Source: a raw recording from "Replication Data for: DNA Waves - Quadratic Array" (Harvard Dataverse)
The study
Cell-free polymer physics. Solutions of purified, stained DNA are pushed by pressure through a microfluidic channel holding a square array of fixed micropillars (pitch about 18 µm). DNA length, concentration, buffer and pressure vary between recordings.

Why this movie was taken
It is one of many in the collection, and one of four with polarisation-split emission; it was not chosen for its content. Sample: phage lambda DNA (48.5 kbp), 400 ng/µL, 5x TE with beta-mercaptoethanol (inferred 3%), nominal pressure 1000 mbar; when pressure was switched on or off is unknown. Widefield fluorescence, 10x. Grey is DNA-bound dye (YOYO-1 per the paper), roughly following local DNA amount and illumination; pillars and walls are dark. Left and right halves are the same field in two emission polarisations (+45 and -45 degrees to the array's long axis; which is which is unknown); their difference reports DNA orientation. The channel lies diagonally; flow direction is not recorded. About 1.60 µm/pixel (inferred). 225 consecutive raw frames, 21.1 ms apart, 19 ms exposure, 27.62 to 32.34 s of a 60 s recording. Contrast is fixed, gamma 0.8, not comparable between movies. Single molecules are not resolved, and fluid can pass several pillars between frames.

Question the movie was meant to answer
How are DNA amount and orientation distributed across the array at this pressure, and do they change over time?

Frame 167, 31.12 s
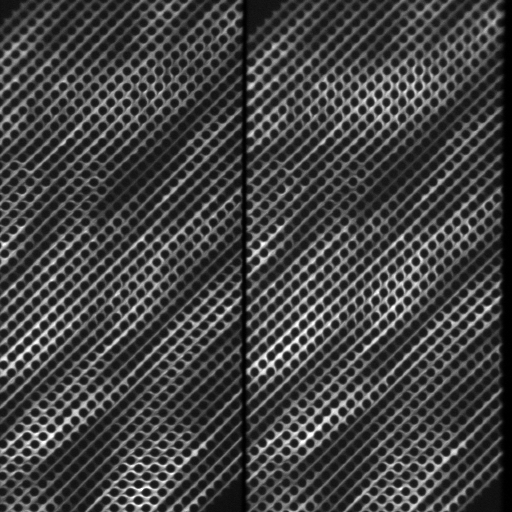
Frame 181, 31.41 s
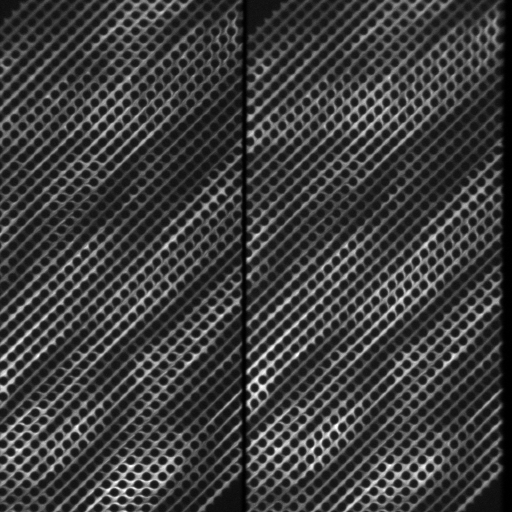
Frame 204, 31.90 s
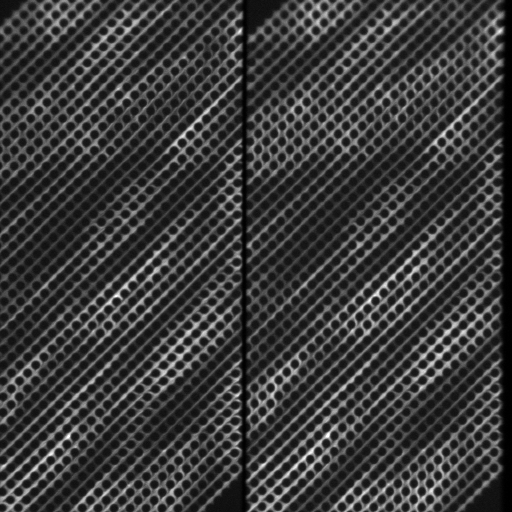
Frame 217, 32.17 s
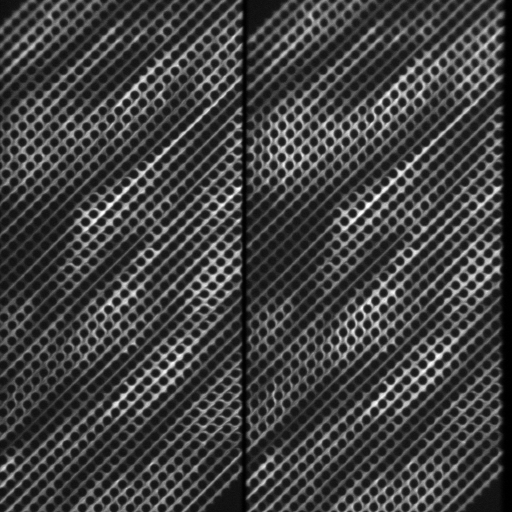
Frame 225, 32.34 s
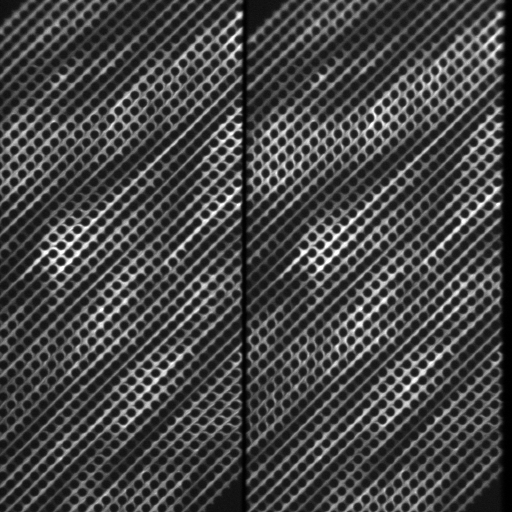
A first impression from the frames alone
A fast DNA streak brakes stepwise and builds a compact bright patch at its head. Seen: a streak enters at about 31.8 s, merges with the links ahead by 32.07-32.17 s, and becomes a multi-lane patch by 32.34 s that is bright in both halves while its source lane fades. The notes put entry near 2 mm/s, then about 40 pillars per second, then about four pillars in 0.17 s; most of the pattern drifts at about ten pillars per second. Inference: open-lane transport and slower linked-patch transport coexist, and their mismatch may concentrate DNA as a traffic jam does. Jam-like accumulation at lane heads could help create the rich patches.

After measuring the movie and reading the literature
A fast DNA streak slows, then spreads sideways
In DNA solution pushed through rows of tiny pillars, the front of a thin bright streak slowed to less than half its speed and became a bright patch several lanes wide; one other streak in the same film did much the same, and why they slow is unknown.

Concentrated DNA pushed through a square pillar array at high pressure breaks into moving rich and poor regions. Some are bright only in lanes between pillar rows; in others DNA also fills the gaps between successive pillars, so neighbouring lanes look linked. The question was whether a fast lane streak brakes and builds a patch at its head.

First, what did not hold. I initially thought the streak slows because it meets gaps already full of DNA. Tested directly, that failed: only 1 of 4, 1 of 6 and 2 of 7 slowed fast fronts, at three thresholds with overlapping events, had clearly filled gaps ahead. In a second event, lane 31, nearby gaps became strongly filled only after the slowing. In the main event one side's gaps were fuller where the tip was still fast. Fluid velocity, needed to say whether DNA, fluid or only a pattern front slowed, cannot be measured here.

What is seen: the streak's tip falls from 52-62 to 20-27 pillars per second in 12 of 12 fits, covering both polarisation halves. One break near frames 208-214 beats smooth alternatives in 10 of 12; repeated steps are not shown. By the end lanes 18-21 are bright at the head, although lanes 18-19 are dim upstream, so sideways supply is inferred. The source lane hardly fades. The reported 2 mm/s entry is nearer 1 mm/s. The lane 31 streak slows in 15 of 15 usable fits and then widens, but more smoothly, and it had also been slow before its fast spell.

That matters. All fast fronts with later data slowed, but 4 of 5, 10 of 11 and 8 of 8 of those with earlier data had also been slow before. Fast spells are brief, partly because fronts were selected at their fastest. Long tracks show no excess of slowing. The movie-wide link between fuller gaps and slower fronts is real but weak (rho -0.19), and gaps usually brighten slightly before lanes.

Could the recording have produced it? The main movie is consecutive raw frames; a 19 ms exposure smears a fast tip by about one pillar, too little to create a twofold drop. Widefield imaging sums over depth, so some brightening could be DNA arriving from another depth. The excerpt ends at frame 225 and the streak enters at the field edge, so its origin and fate are unseen. The 25 mbar movie, averaged in pairs, is a low-pressure contrast only.

The source paper was not seen. The nearest paper opened, PMC10893274, reports DNA accumulating in and shedding from pillar gaps in square arrays. What remains new is two measured slow-downs, with gap filling clearly following in one.

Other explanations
1. Jam-like accumulation at a slowing head (20%). For: lane peak rises about 1.5-fold; links fill after the slowing in lane 31; its upstream lane empties at threshold 140. Against: in lane 20 the source hardly fades; the peak is already high when slowing begins; movie-wide, links lead lanes at 68% of sites.
2. Slow transport in linked patches brakes the streak (10%). For: rho -0.19 between front speed and link brightness (bootstrap -0.28 to -0.08); lanes 21-23 were linked beside the break in event 1. Against: the failed gap tests above.
3. Oblique wave front whose apparent lane speed changes without DNA or fluid slowing (not excluded; overlaps the best explanation). For: lane 19 rises slightly before lane 20 at rows 7-12; pattern speed need not be fluid speed.
4. Global slowing (under 5%): fronts were faster at that time, median 22.1 against 14.5-19.5 pillars/s.
5. Aliasing, threshold, illumination or polarisation artefact (under 5%): 12 of 12 fits agree, both halves.
6. DNA entering from another depth: widefield sums over depth, so part of the brightening could be this; not testable.

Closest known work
PMC10893274 (opened), nearest: square arrays have DNA-poor gaps along the flow and periodic accumulation and shedding of DNA in gap vortices; in sparse arrays a shed blob triggers shedding downstream. Same: gaps filling and emptying with DNA in a square array. Differs: no tracked lane streak, front speed or patch growth in the passages read.
PMC10603618 (opened): waves with 'fairly abrupt accumulation of DNA in the vortices', flow inside waves differing from the bulk direction, viscosity feedback suggested. Differs: triangular pillars; no streak followed in the passages read.
PMC9611613 (opened): instabilities in lateral position and concentration at high DNA concentration; less close.
PMC6368571 (search result only, not opened): elastic waves with stress-dependent speed.
Left as new: two measured slow-downs and the order slowing, then gap filling, in the lane 31 event.

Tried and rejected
- Braking caused by pre-filled gaps, my own first reading: against it in the survey and in lane 31, mixed in lane 20.
- A general braking law: long tracks slow in 0.36-0.50 of cases; fast starters slow (4 of 5 at threshold 95) but fast enders began slower (3 of 4). The survey gives the same symmetry.
- Stepwise braking: not shown; in lane 31 even a single break is not preferred.
- Passive filling of links from lanes as a rule: links lead on average.
- Streak-type rises: 27 sites, 7 lane/time blocks, links 0.69 to 1.06 over 18 frames; regression to the mean could explain it.
- Separate fast ripples giving fluid speed: none clear.
- Polarisation change in the patch: no clear pattern.
- Saturation, repeated frames, global slowdown.

